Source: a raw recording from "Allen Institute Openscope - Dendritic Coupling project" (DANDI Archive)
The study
The authors image distal apical dendrites and cell bodies of pyramidal neurons at the same time in mouse visual cortex, to ask whether their coupling depends on how well visual input matches predictions. Mice were habituated to Gabor-patch sequences and natural movies, whose patterns were violated in later sessions.

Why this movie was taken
It is one recording of many, not chosen for what it shows, from a session without violations. Awake head-fixed female mouse 655580 (Rbp4-Cre;Camk2a-tTA;Ai93, 107 days old), free to run on a wheel; anteromedial visual area. Layer 5 pyramidal neurons express GCaMP6f (brighter when calcium rises). Two-photon planes recorded together: left, nominal depth 11 µm, aimed at apical dendrites; right, 345 µm, aimed at cell bodies. A bright cell can ghost at the same spot in the other panel. Blank screen 0 to 9.8 s, then Gabor sequences ('rotate' block: four 0.3 s images, 0.3 s blank, every 1.5 s) to 50.1 s. The mouse ran mainly from about 10 to 22 s (2.5 s means up to 15 cm/s). Motion-corrected and denoised by the authors; three raw frames (9.5 Hz) averaged per frame, about 0.3 s, which blurs responses to single images. Contrast is fixed but separate for each panel; orientation may be rotated or mirrored. Scale not recorded.

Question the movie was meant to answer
Does calcium signal in the dendritic and cell-body planes change with visual stimulation or running, and do the two planes change together?

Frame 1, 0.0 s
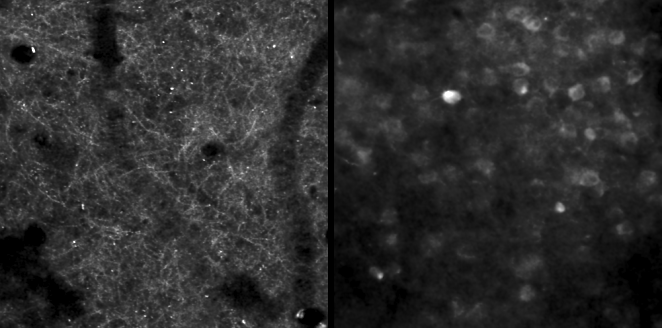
Layer 5 pyramidal neurons span the cortical depth: each cell body sits deep, mainly collecting local and sensory-driven input on its basal dendrites, while its apical dendrite climbs to a tuft near the pia, where long-range feedback arrives. From other work, tuft calcium spikes can promote somatic burst firing, and back-propagating spikes can help trigger them. GCaMP6f reports calcium in both compartments, so the experiment can ask whether Gabor sequences and running move them together. Tufts from many neurons intermingle, so these branches cannot be assigned to the cell bodies seen here.

The screen is blank and the main running bout has not begun, so this is a baseline. The superficial plane holds a dense mesh of thin processes with small bright points, probably branches crossing the plane, varicosities or spines; blood vessels, which lack the indicator, probably leave the dark bands and round gaps. In the deep plane, many somata are dim rings because GCaMP6f is largely excluded from the nucleus, consistent with low resting calcium. A few are much brighter and appear filled, including one left of the close-up. They may be spiking, or may carry excess indicator that has entered the nucleus; only changes over time can distinguish these.

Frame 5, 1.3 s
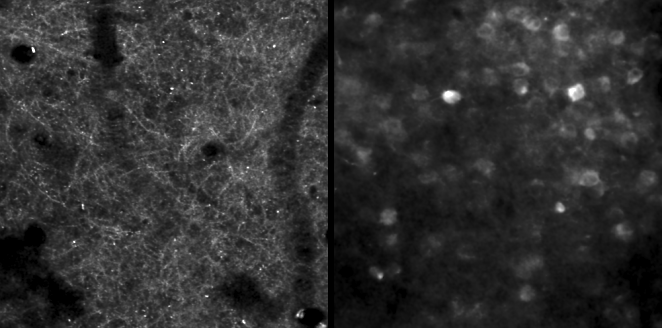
A few layer 5 neurons become active although the screen is blank and the main running bout has not started, so this is ongoing cortical activity rather than a response to the Gabors. The angular soma at upper right starts to brighten clearly at 0.9 s and is strongly bright by 1.3 s; GCaMP6f responds to single spikes faster than this, so the climb probably reflects a train of spikes adding calcium. By 1.3 s a soma above it and one at lower left also light up, and another at lower right brightens more modestly. Most neighbours stay dim, so firing is sparse; the near-coincidence could be shared input or chance.

The brightest filled soma holds steady, which favours excess indicator over a passing burst, though steady firing remains possible. In the tuft plane, a short branch segment near the edge is bright at 0.6 and 0.9 s, and another on the opposite side at 1.3 s, probably local dendritic calcium. The unlit mesh rises only slightly with the somata, by about 1.5%. That could be weak activity in many processes, but out-of-focus light or a small axial movement would look the same.

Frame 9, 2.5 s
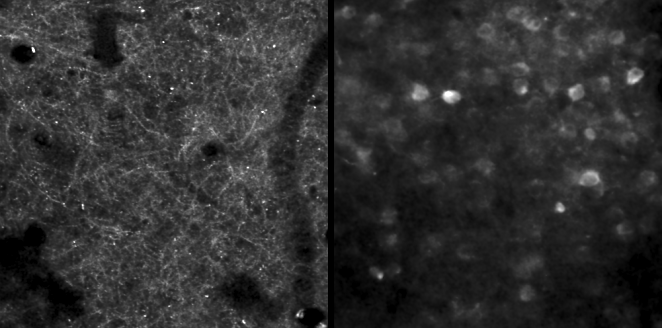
Activity passes from one small set of layer 5 neurons to another, still under a blank screen and before the main running bout. The neurons that lit up by 1.3 s fall quiet: the lower-left soma and the one above the angular soma have largely dimmed by 1.6 to 1.9 s, as expected when spiking stops and calcium is pumped out or buffered. The angular soma drops quickly, then levels off, perhaps because of continued low-rate firing or a brighter baseline. Meanwhile, the soma just left of the steady filled one rises abruptly at 2.2 s and further by 2.5 s, while two on the right brighten over a similar period, probably firing repeatedly. This staggered turnover argues against one shared volley.

In the tuft plane, the upper-left segment fades after 1.3 s, and different short segments brighten between 1.9 and 2.5 s. Their timing overlaps the new somatic events, but local input could equally explain them; the mesh overall stays flat.

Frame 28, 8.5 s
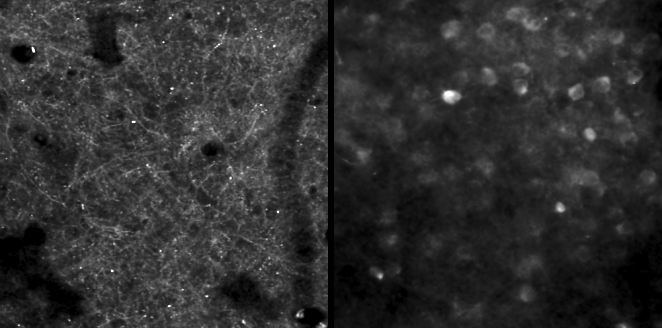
Spontaneous firing intensifies and then subsides in layer 5, still under a blank screen and before the main running bout. At 2.8 s the angular soma bursts again, more strongly than at 1.3 s, together with the lower-left soma, an upper-left one and the far-right ring. This near-synchronous group suggests shared input, since two of the cells had also brightened together at 1.3 s. The upper-left soma fires again at 4.1 s, alongside the far-right ring and the lower compact soma, and all then decline over one to two seconds as calcium is cleared. The soma left of the steady filled one and the large ring-shaped soma at right are mostly down by 3.5 s. After a quiet spell around 7 s, several upper somata begin to rise, most clearly one in the top row at 8.5 s; rising arousal before running could contribute, but so could chance.

In the tuft plane, the 2.8 s burst brings no widespread branch event, so strong somatic firing need not fill the visible tufts. Short segments flash at 4.1 s, several more flash together at 6.3 s, and one oblique branch stays bright from 6.3 through 8.5 s. That outlasts a single brief transient and probably reflects repeated branch activity, though a slight focus shift is possible.

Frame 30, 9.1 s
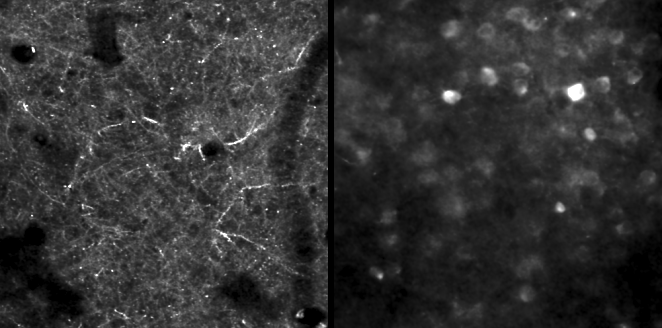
Several apical branches and a few layer 5 somata now become active within the same half second, the closest match between the planes so far. The screen is still blank and the main running bout has not begun, so a Gabor response is ruled out; rising arousal before running is a plausible shared drive, but chance remains possible.

In the tuft plane, a forked branch and beaded segments across the field light up at 8.8 s. By 9.1 s they are still bright, and the curved branch beside the round vessel gap and others near both edges have joined them. Such extended, connected signals suggest branch-wide calcium entry, through dendritic spikes or back-propagating bursts, rather than isolated synaptic inputs. The unlit mesh rises by under 2%, far less than the branches, which argues against a focus shift.

The angular soma rises modestly at 8.8 s, then sharply, probably a burst, and several upper somata also brighten. Two blurred, out-of-focus cells in the deep plane follow the branches closely: one rises with the fork from 8.8 s and another with the curved branch at 9.1 s. They are candidate parents of those branches. The fork peaks one frame before its blurred partner, but slower somatic signals could produce that lag, so it cannot show that tufts drove the cell.

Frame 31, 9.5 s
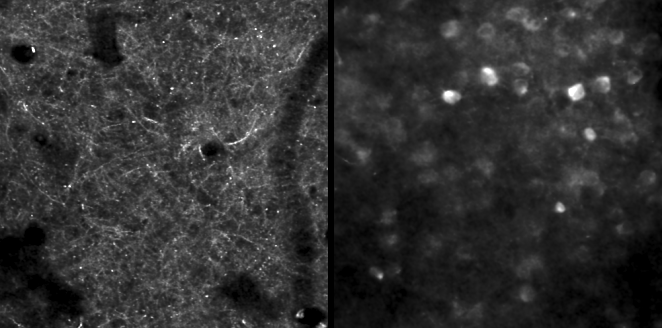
The branch-wide tuft event is ending while somatic activity shifts between neurons, so the match between the planes at 9.1 s was brief. In the tuft plane, the forked branch falls almost back into the mesh by 9.5 s. The curved branch beside the round vessel gap dims but stays visible, suggesting longer or later calcium entry there. Thin dendrites have a large surface for their volume, so they can clear calcium within a few hundred milliseconds; this fast loss fits one brief shared event rather than sustained branch firing.

In the deep plane, the angular soma has begun to fall but remains bright, as expected when a burst stops and a larger cell body clears calcium more slowly. Meanwhile, the soma to its right and the upper one beside the steady filled cell brighten further, probably through continued spiking. These cells rise while most tuft branches fall, which weakens the case for a single shared drive. The Gabors have not yet started, so this remains spontaneous.

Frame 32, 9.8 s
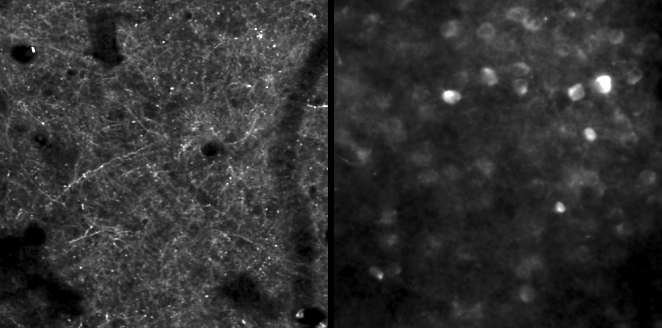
Activity is handed over again in both planes: a new set of tuft branches lights up while firing shifts to a different layer 5 soma. The soma to the right of the angular one, already rising at 9.5 s, now brightens sharply through its whole body, probably a high-frequency burst. The angular soma and the upper one beside the steady filled cell fall substantially in the same 0.3 s, so their spiking has probably slowed or stopped.

In the tuft plane, a long oblique branch at left brightens along much of its length, as do a branching process below it and a short segment near the right edge. The curved branch by the round vessel gap drops almost to baseline. Such long stretches again suggest branch-wide calcium entry, and a back-propagating burst could produce it, but no branch can be tied to the bursting cell. This frame falls at Gabor onset and just before the main run, so with averaging and GCaMP6f's rise time a visual response is doubtful, while arousal remains possible.

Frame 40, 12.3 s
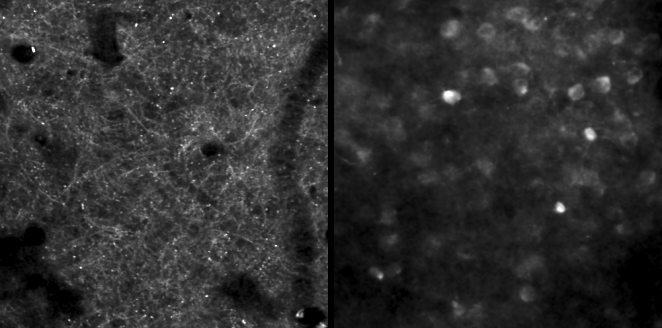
Layer 5 bursts wind down as the Gabors and running begin, so neither produces a visible population-wide burst. The fall is not a simple shutdown, though: the tuft mesh and the deep background stay about 1% above their early level until about 12 s, which could reflect weak diffuse activity, out-of-focus light or slight movement. In the tuft plane, the long oblique branch surges along its length at 10.1 s and is almost gone by 10.7 s. That fits a brief branch-wide calcium event. It peaks about 0.3 s after the soma right of the angular one reached its own peak, so a back-propagating burst from that cell is a plausible cause, although one coincidence cannot prove the link. Because the branch was already rising at 9.8 s, it is hard to credit to the first image.

Other short segments, including a curved one and one at the lower edge, are lit at 10.7 to 11.0 s, then fade. From 11.3 s, into the second sequence, few branches stand out.

The soma right of the angular one drops by 10.7 s, with a small rebound near 11.7 s. The compact lower-right soma instead peaks around 11.0 s and fades gradually, showing that a filled-looking cell can still change its firing. An upper soma brightens modestly by 12.0 s.

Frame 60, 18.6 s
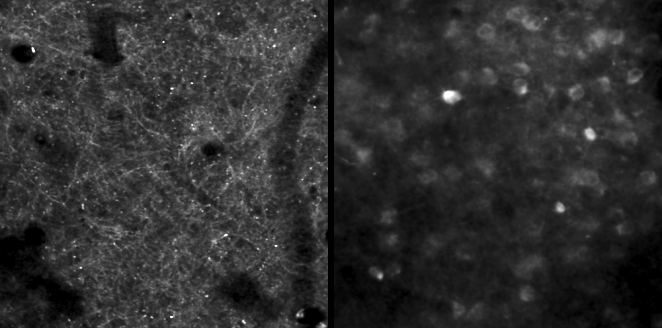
Layer 5 firing stays sparse and asynchronous as the mouse runs and the Gabor sequences repeat, so neither visibly lifts the whole population. Several somata wind down: the upper soma that had brightened by 12.0 s sinks into background by 14.5 s, and the angular soma and its right-hand neighbour dim over the same period, as expected when spiking slows and calcium is cleared. The lower compact bright soma fades over several seconds, too slowly for one GCaMP6f transient, so its firing probably tapers.

Other cells take over separately. A soma at the lower edge fires twice, at 13.9 and 16.1 s, the upper compact soma peaks near 15.4 s, and a blurred upper-right group brightens at 18.3 s with one top-row soma. The far-right ring is slightly raised by 18.6 s.

In the tuft plane, short segments flash at 15.4 s, while one lower oblique segment is lit at 18.3 to 18.6 s, probably local activity. No widespread branch event occurs. The 15.4 s match with one soma could be chance. The mesh settles slightly in the middle of the run and recovers only a little by 18.6 s, so it does not simply follow running speed. Selective tuning or mixed effects of running could hide in this turnover.

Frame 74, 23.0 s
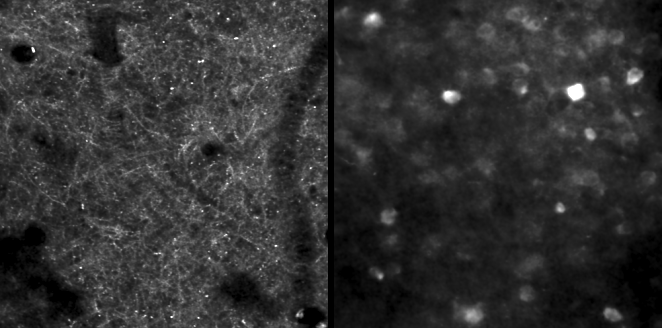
Layer 5 activity strengthens as running ends, as staggered bursts in separate cells, some of them matched by single tuft branches. The far-right ring flares at 19.9 s and fades over about a second. The blurred upper-right group then peaks at 20.8 to 21.1 s, in the same two frames as a long curved tuft branch lights along its length. That fits a branch-wide calcium event and a burst in one neuron or in two driven together. An upper soma beside the steady filled cell bursts at 21.1 s. The angular soma, still a ring at 21.4 s, is intensely bright from 22.1 through 23.0 s, probably from a sustained spike train; it reaches the display ceiling, so its filled look is not informative. By 23.0 s the far-right ring has risen again, and somata at the upper-left and lower edges have joined. The angular soma did not flare in the preceding Gabor sequences, so a fixed visual response is unlikely; the end of running is a possible influence.

A short tuft segment beside the large vessel is lit at 22.1 to 23.0 s, as it was during this soma's burst at 9.1 s, but it stayed nearly dark during the bursts at 1.3 and 2.8 s. It may belong to the angular cell, with only its largest bursts reaching the tuft. The mesh rises about 1%.

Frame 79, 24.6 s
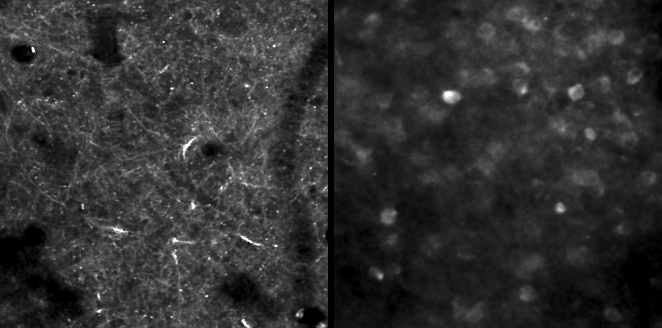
The bursting layer 5 somata wind down together, then two separate sets of tuft branches light up, each with a dim, blurred partner in the deep plane. The angular soma falls by 23.6 s, then more slowly, while the upper-left, lower-edge and far-right cells also fade, so their bursts have probably ended. As it dims, the angular soma's paler centre reappears, supporting display saturation as the cause of its filled look.

In the tuft plane, two segments beyond the large vessel and several fainter ones flash around 24.0 s, as a blurred lower-right cell rises by about a fifth. At 24.6 s the curved branch by the round vessel gap and several segments below it brighten abruptly, together with a blurred cell near the centre of the deep plane and smaller rises in other blurred cells. No lit branch lies directly over the lower-right cell, and its broad, soma-like glow makes crosstalk an unlikely cause. Each set may therefore be one neuron's tuft, driven by a dendritic spike or a back-propagating burst, with its cell body out of focus; shared feedback to several cells is an alternative. The sharp somata miss these events, so coupling would be overlooked if only in-focus cells were counted. The 24.6 s event falls near the end of a Gabor sequence, but earlier sequences gave no matching surge.

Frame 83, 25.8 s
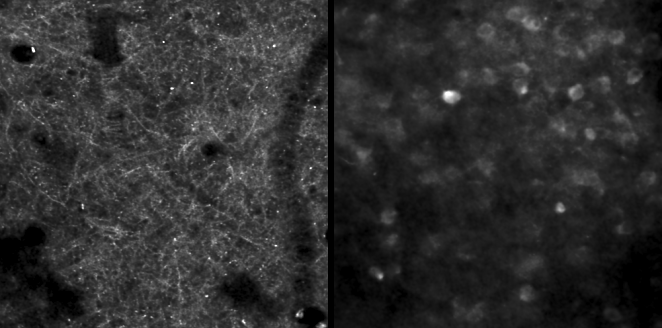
The tuft event proves brief, and its blurred deep partner fades with it while other layer 5 somata fire. The scattered bright segments dim by 24.9 s and are almost back in the mesh by 25.2 s; the blurred central cell falls by nearly the same fractions in the same frames. Their shared rise and fall favours one common event, perhaps in a single neuron, over independent local inputs, though shared feedback could still explain it. At 24.9 s, and more faintly at 25.2 s, a thin branch running down from beside the curved one lights along its length, probably late branch-wide calcium entry.

A soma left of the compact one near the angular cell brightens abruptly at 24.9 s, holds to 25.2 s, then falls close to baseline by 25.8 s, which suggests a short burst. A blurred upper cell and the lower-left soma also peak at 24.9 s. These follow the first tuft flash by about 0.3 s, but nothing links them to those branches. A new Gabor sequence began near 24.8 s, so a visual contribution is possible but needs repetition. By 25.8 s the background in both planes has begun to sink from its level around the end of running.

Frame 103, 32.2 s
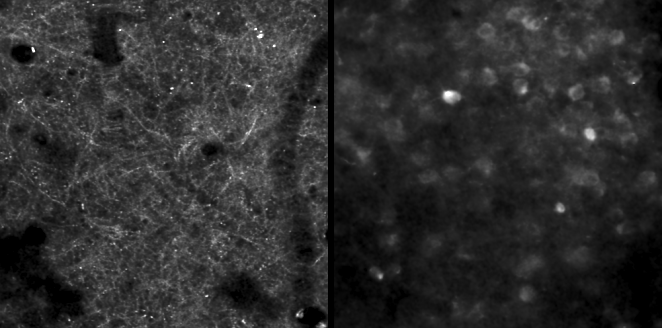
Layer 5 tufts produce another widespread event, and a blurred cell in the deep plane rises and falls with it. From 30.9 s, peaking at 31.2 s, about a dozen separate branch segments light up across the tuft plane, and by 32.2 s nearly all have faded. The same segments had lit more weakly at 24.0 s and again at 28.7 s, and the blurred lower-right cell rose each time, most strongly at 31.2 s. No lit branch lies at its position, so crosstalk is an unlikely cause. Three graded repeats favour one neuron's tuft and its out-of-focus soma, active together through dendritic spikes or back-propagating bursts, over chance; two cells sharing drive cannot be excluded. In V1, almost all tuft transients are also seen in the soma [PMC6974354].

Somatic firing can also lack a clear tuft partner. At 29.0 s the upper soma beside the steady filled cell flares, then returns to a dim ring by 29.9 s. A different oblique branch lights at 29.3 to 29.6 s, but it stayed dark during that soma's earlier bursts. By 32.2 s the compact soma below the angular one brightens, after most segments fade.

The three repeats fall about 0.7, 0.9 and 0.1 to 0.4 s into their Gabor sequences, so a fixed visual response is unlikely.

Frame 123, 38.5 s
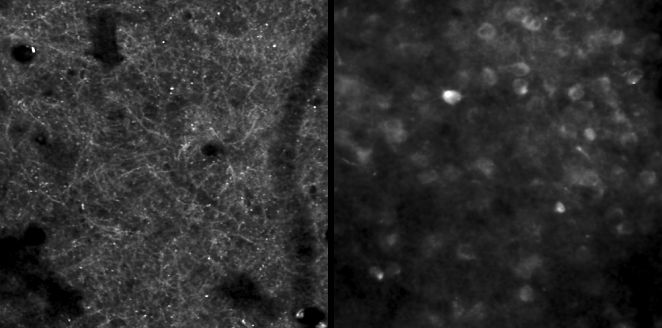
Layer 5 activity falls back to sparse, mostly separate events after the widespread tuft surge. The compact soma below the angular one drops by 33.1 s, as expected when firing slows and calcium is cleared. An upper-left soma bursts at 33.4 to 33.7 s with no widespread tuft event. The upper soma beside the steady filled cell, which flared at 29.0 s, flares again at 35.3 s and is a dim ring by 36.3 s, probably another short burst. Both flares fall around the end of a sequence or the following blank, so a visual contribution is possible, but two events cannot establish it. A left-hand soma brightens at 38.1 s.

In the tuft plane, an oblique segment lights with the 35.3 s burst; it is the branch that stayed bright from 6.3 to 8.5 s, but it was dark during the same soma's 29.0 s burst, so the match may be chance. Points beside the round vessel gap brighten at 37.5 s, then partly fade, probably local calcium entry. The mesh changes little.

A thin process in the deep plane brightens gradually from about 37 s and clearly at 38.5 s. A blurred soma to its right climbs over the same frames, so the process may be one of its dendrites, accumulating calcium over repeated activity.

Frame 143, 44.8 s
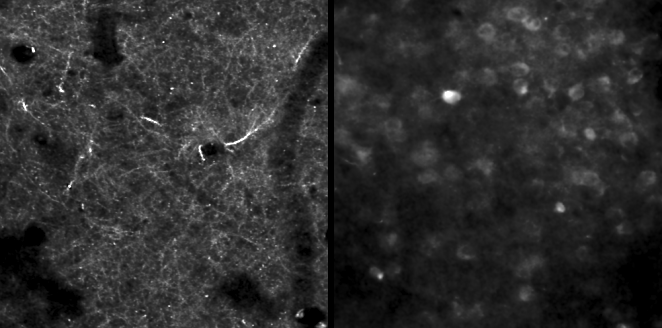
Layer 5 tufts produce two brief branch events, each with a partner in the deep plane. At 43.8 to 44.1 s a long branch and a few shorter segments light up, then go dark by 44.4 s; a soma at the top edge rises and falls with them, peaking at 44.1 s. At 44.8 s the curved branch beside the round vessel gap lights intensely along its length, with a short segment across the gap and others to the left and near the large vessel. These are the segments that lit at 9.1 s, and the same blurred deep cell brightens both times, by about a fifth. The repeat favours one neuron's tuft and its out-of-focus soma. A lit segment overlaps that cell's position, but its glow is rounder and broader than the branch, and other bright branches leave almost no trace in the deep plane, so crosstalk is unlikely to explain it. The first occurrence came on the blank screen, so these branches do not need the Gabors.

Other cells fire alone: the blurred upper-right group at 40.3 to 40.7 s and one at the left edge, which peaks at 42.6 s and decays over about a second. The deep thin process flares more strongly at 39.7 s and fades by 40.7 s, again with the blurred soma to its right, which strengthens the case that they belong together.

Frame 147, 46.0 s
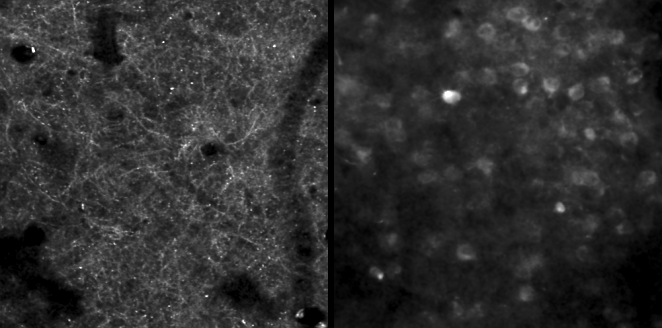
The widespread tuft event ends as one, and layer 5 activity then moves to separate cell bodies. The curved branch and the scattered segments all dim together by 45.1 s and are nearly back in the mesh by 45.4 s. This shared time course again favours one brief dendritic spike or back-propagating burst, either in one tuft or in several driven together. The blurred deep cell that rose with them fades a little more slowly, as expected for a larger compartment or for continued spiking.

A lower soma then brightens at 45.4 s, peaks at 45.7 s and partly falls by 46.0 s, probably a short burst, with no matching tuft branch. At 46.0 s the ring-shaped soma left of the angular one and another near the top edge brighten, and the background in both planes starts to rise slightly. A new sequence began about 0.2 s earlier, so a visual contribution is possible but unproven.

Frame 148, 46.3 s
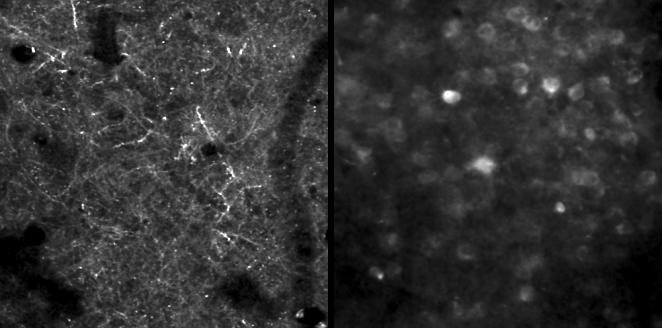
Layer 5 tufts produce another widespread event, this time with a sharp rise in in-focus somata in the same 0.3 s, among the strongest matches between the planes so far. Beaded branches light up along their lengths beside the round vessel gap and below it, with others toward the upper-left vessels, while the mesh rises by only about 1%. This suggests branch-wide calcium entry through dendritic spikes or back-propagating bursts. Some of these branches, including the lower fork, also lit at 8.8 to 9.1 s on the blank screen; most did not, so at least two tufts are probably active.

In the deep plane, an irregular soma with a short tapering process jumps from dim to bright, probably a high-frequency burst, and a ring-shaped soma in the upper row brightens too. A blurred deep cell below the irregular one rises as well, as it did with the fork at 8.8 to 9.1 s, so it remains the best candidate parent of that branch. No comparably lit branch lies at the irregular soma's position, so crosstalk is an unlikely cause. Shared drive to these cells could explain the coincidence, but the averaging hides which came first. The event comes about half a second into a sequence, so a visual contribution is possible, although most sequences lack such a surge.

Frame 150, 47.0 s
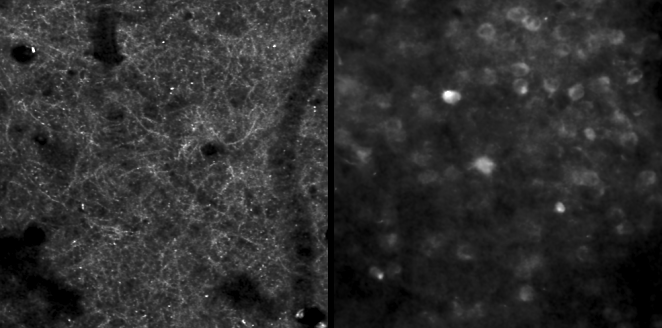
The widespread tuft event ends within about 0.6 s, while the irregular soma that rose with it keeps gaining calcium for another 0.3 s. The branches fade unevenly. By 46.7 s the lower fork and other segments shared with the 9.1 s event have mostly lost half or more of their signal, while many of the other segments keep two thirds or more. By 47.0 s all are almost back in the mesh. Because the faster-fading branches are the ones that had lit together before, separate tufts are more likely than uneven clearance along one tuft. The blurred deep cell that accompanied the fork on both occasions also loses more than half its signal by 46.7 s, matching its presumed branches.

The irregular soma peaks at 46.7 s, then dims but stays well above baseline at 47.0 s. It probably kept spiking briefly after the tuft signal began to fall, though calcium signals in layer 5 somata also rise and decay more slowly than in dendrites [PMC6974354], so the lag does not show that the tuft drove it. The ring-shaped soma in the upper row drops sharply by 46.7 s, so the irregular cell is not the only candidate partner for the remaining branches.

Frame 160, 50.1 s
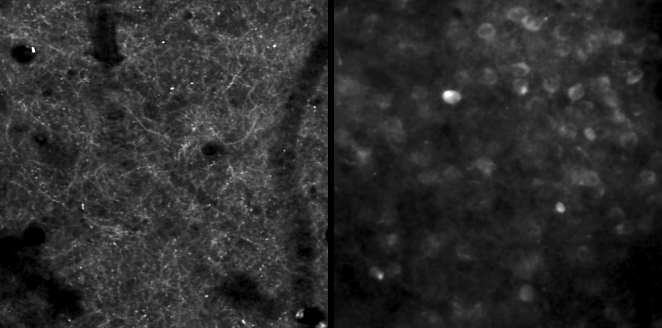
Layer 5 activity settles as the recording ends. The irregular soma drops steeply by 47.6 s, then fades slowly to a dim outline, so its burst has probably ended and calcium is being cleared.

The thin process in the deep plane flares again at 47.6 s, dims by 47.9 s and is almost gone by 48.5 s. The blurred soma to its right rises with it and peaks one frame later, as in the flares near 38.5 and 39.7 s. Three repeats make it probable that the process is a dendrite of that cell. In the tuft plane, the curved branch by the round vessel gap and its companion segments brighten modestly at 47.9 to 48.2 s, then fade; their usual blurred partner shows no clear rise, so a weak event may be confined to the branches or lost in the noise. These events fall early in one sequence, but the sequence beginning near 48.8 s brings no comparable flare.

Across the movie, neither Gabors nor running visibly lifts the whole population. Most large tuft events did have a soma-like partner in the deep plane, often blurred, and three branch sets returned with the same partner. Somatic bursts without a tuft event were common. Without traced branches, these pairs remain candidates for single neurons.

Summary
Layer 5 pyramidal neurons combine inputs near their deep cell bodies with long-range feedback to their superficial tufts. In V1, almost all tuft calcium transients also appear in the soma, while about 40% of somatic ones fade before the tuft [PMC6974354]. Here, GCaMP6f showed sparse, changing activity in both compartments. Under the blank screen, groups of somata fired at 1.3 and 2.8 s with little tuft response; at 8.8 to 9.1 s the largest tuft event of the movie lit many branches as several somata rose. Gabors and running began without a population-wide burst. Activity stayed staggered through running, and the angular soma burst strongly at 22.1 to 23.0 s as running ended. Further tuft surges at 24.0, 24.6, 28.7, 31.2, 44.1, 44.8 and 46.3 s mostly faded within about a second, which suggests branch-wide calcium entry. Each had a soma-like partner in the deep plane, usually a dim, blurred cell; only at 46.3 s were the partners strong and in focus. By 50.1 s both planes were near their starting state.

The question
Partly answered. Neither Gabors nor running visibly drove either plane as a whole: neither plane's average showed a clear rhythm at the sequence period, and surges began anywhere from the start to the end of a sequence. The largest came on the blank screen, before the main run. A selective visual contribution remains open. The faint mesh and deep background did drift together (r about 0.8). Both were slightly raised from about 9 to 12 s and 20 to 25 s, around the start and end of running, but not in mid-run. Movement, out-of-focus light or crosstalk could add to this. At the level of events, coupling was common but asymmetric: most tuft surges had a deep-plane partner, whereas many somatic bursts had no tuft event. One running bout, 0.3 s averaging and untraced branches prevent a measure of coupling within single neurons.

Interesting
1. Three sets of tuft branches return with the same blurred deep cell: one at 24.0, 28.7 and 31.2 s, the curved branch set at 9.1 and 44.8 s, and the lower fork at 8.8 to 9.1 and 46.3 s. They may be single neurons' tufts and somata, or co-driven cells. For the first two sets, shifting the traces in time never gave as good a match; the fork and the single events are weaker. Crosstalk is unlikely, since two of the three cells have no lit branch over them. In two other recordings of this mouse, 6 of 15 surges had a partner better than most time-shifted matches. Test: trace the branches to somata in a z-stack.

2. The angular soma burst at least four times, but a nearby tuft segment lit only at 9.1 and 22.1 to 23.0 s, its brightest bursts. If it is that cell's branch, only strong bursts reach the tuft; confidence is low to moderate. Test: sparse labelling with somatic recording.

3. Somata often lose calcium more slowly than tufts. At 46.7 s the irregular soma peaks as branches fade, and the blurred partner at 44.8 s also outlasts its branches. This fits the slower somatic kinetics reported in V1 [PMC6974354], or continued firing. Test: faster imaging.

4. One filled soma stays bright throughout, drifting by about a tenth with no bursts, while two compact, filled-looking somata vary. The steady cell probably carries excess indicator and may be unhealthy; confidence is moderate, as its centre is at the display ceiling. Test: examine nuclear filling and evoked responses across sessions.

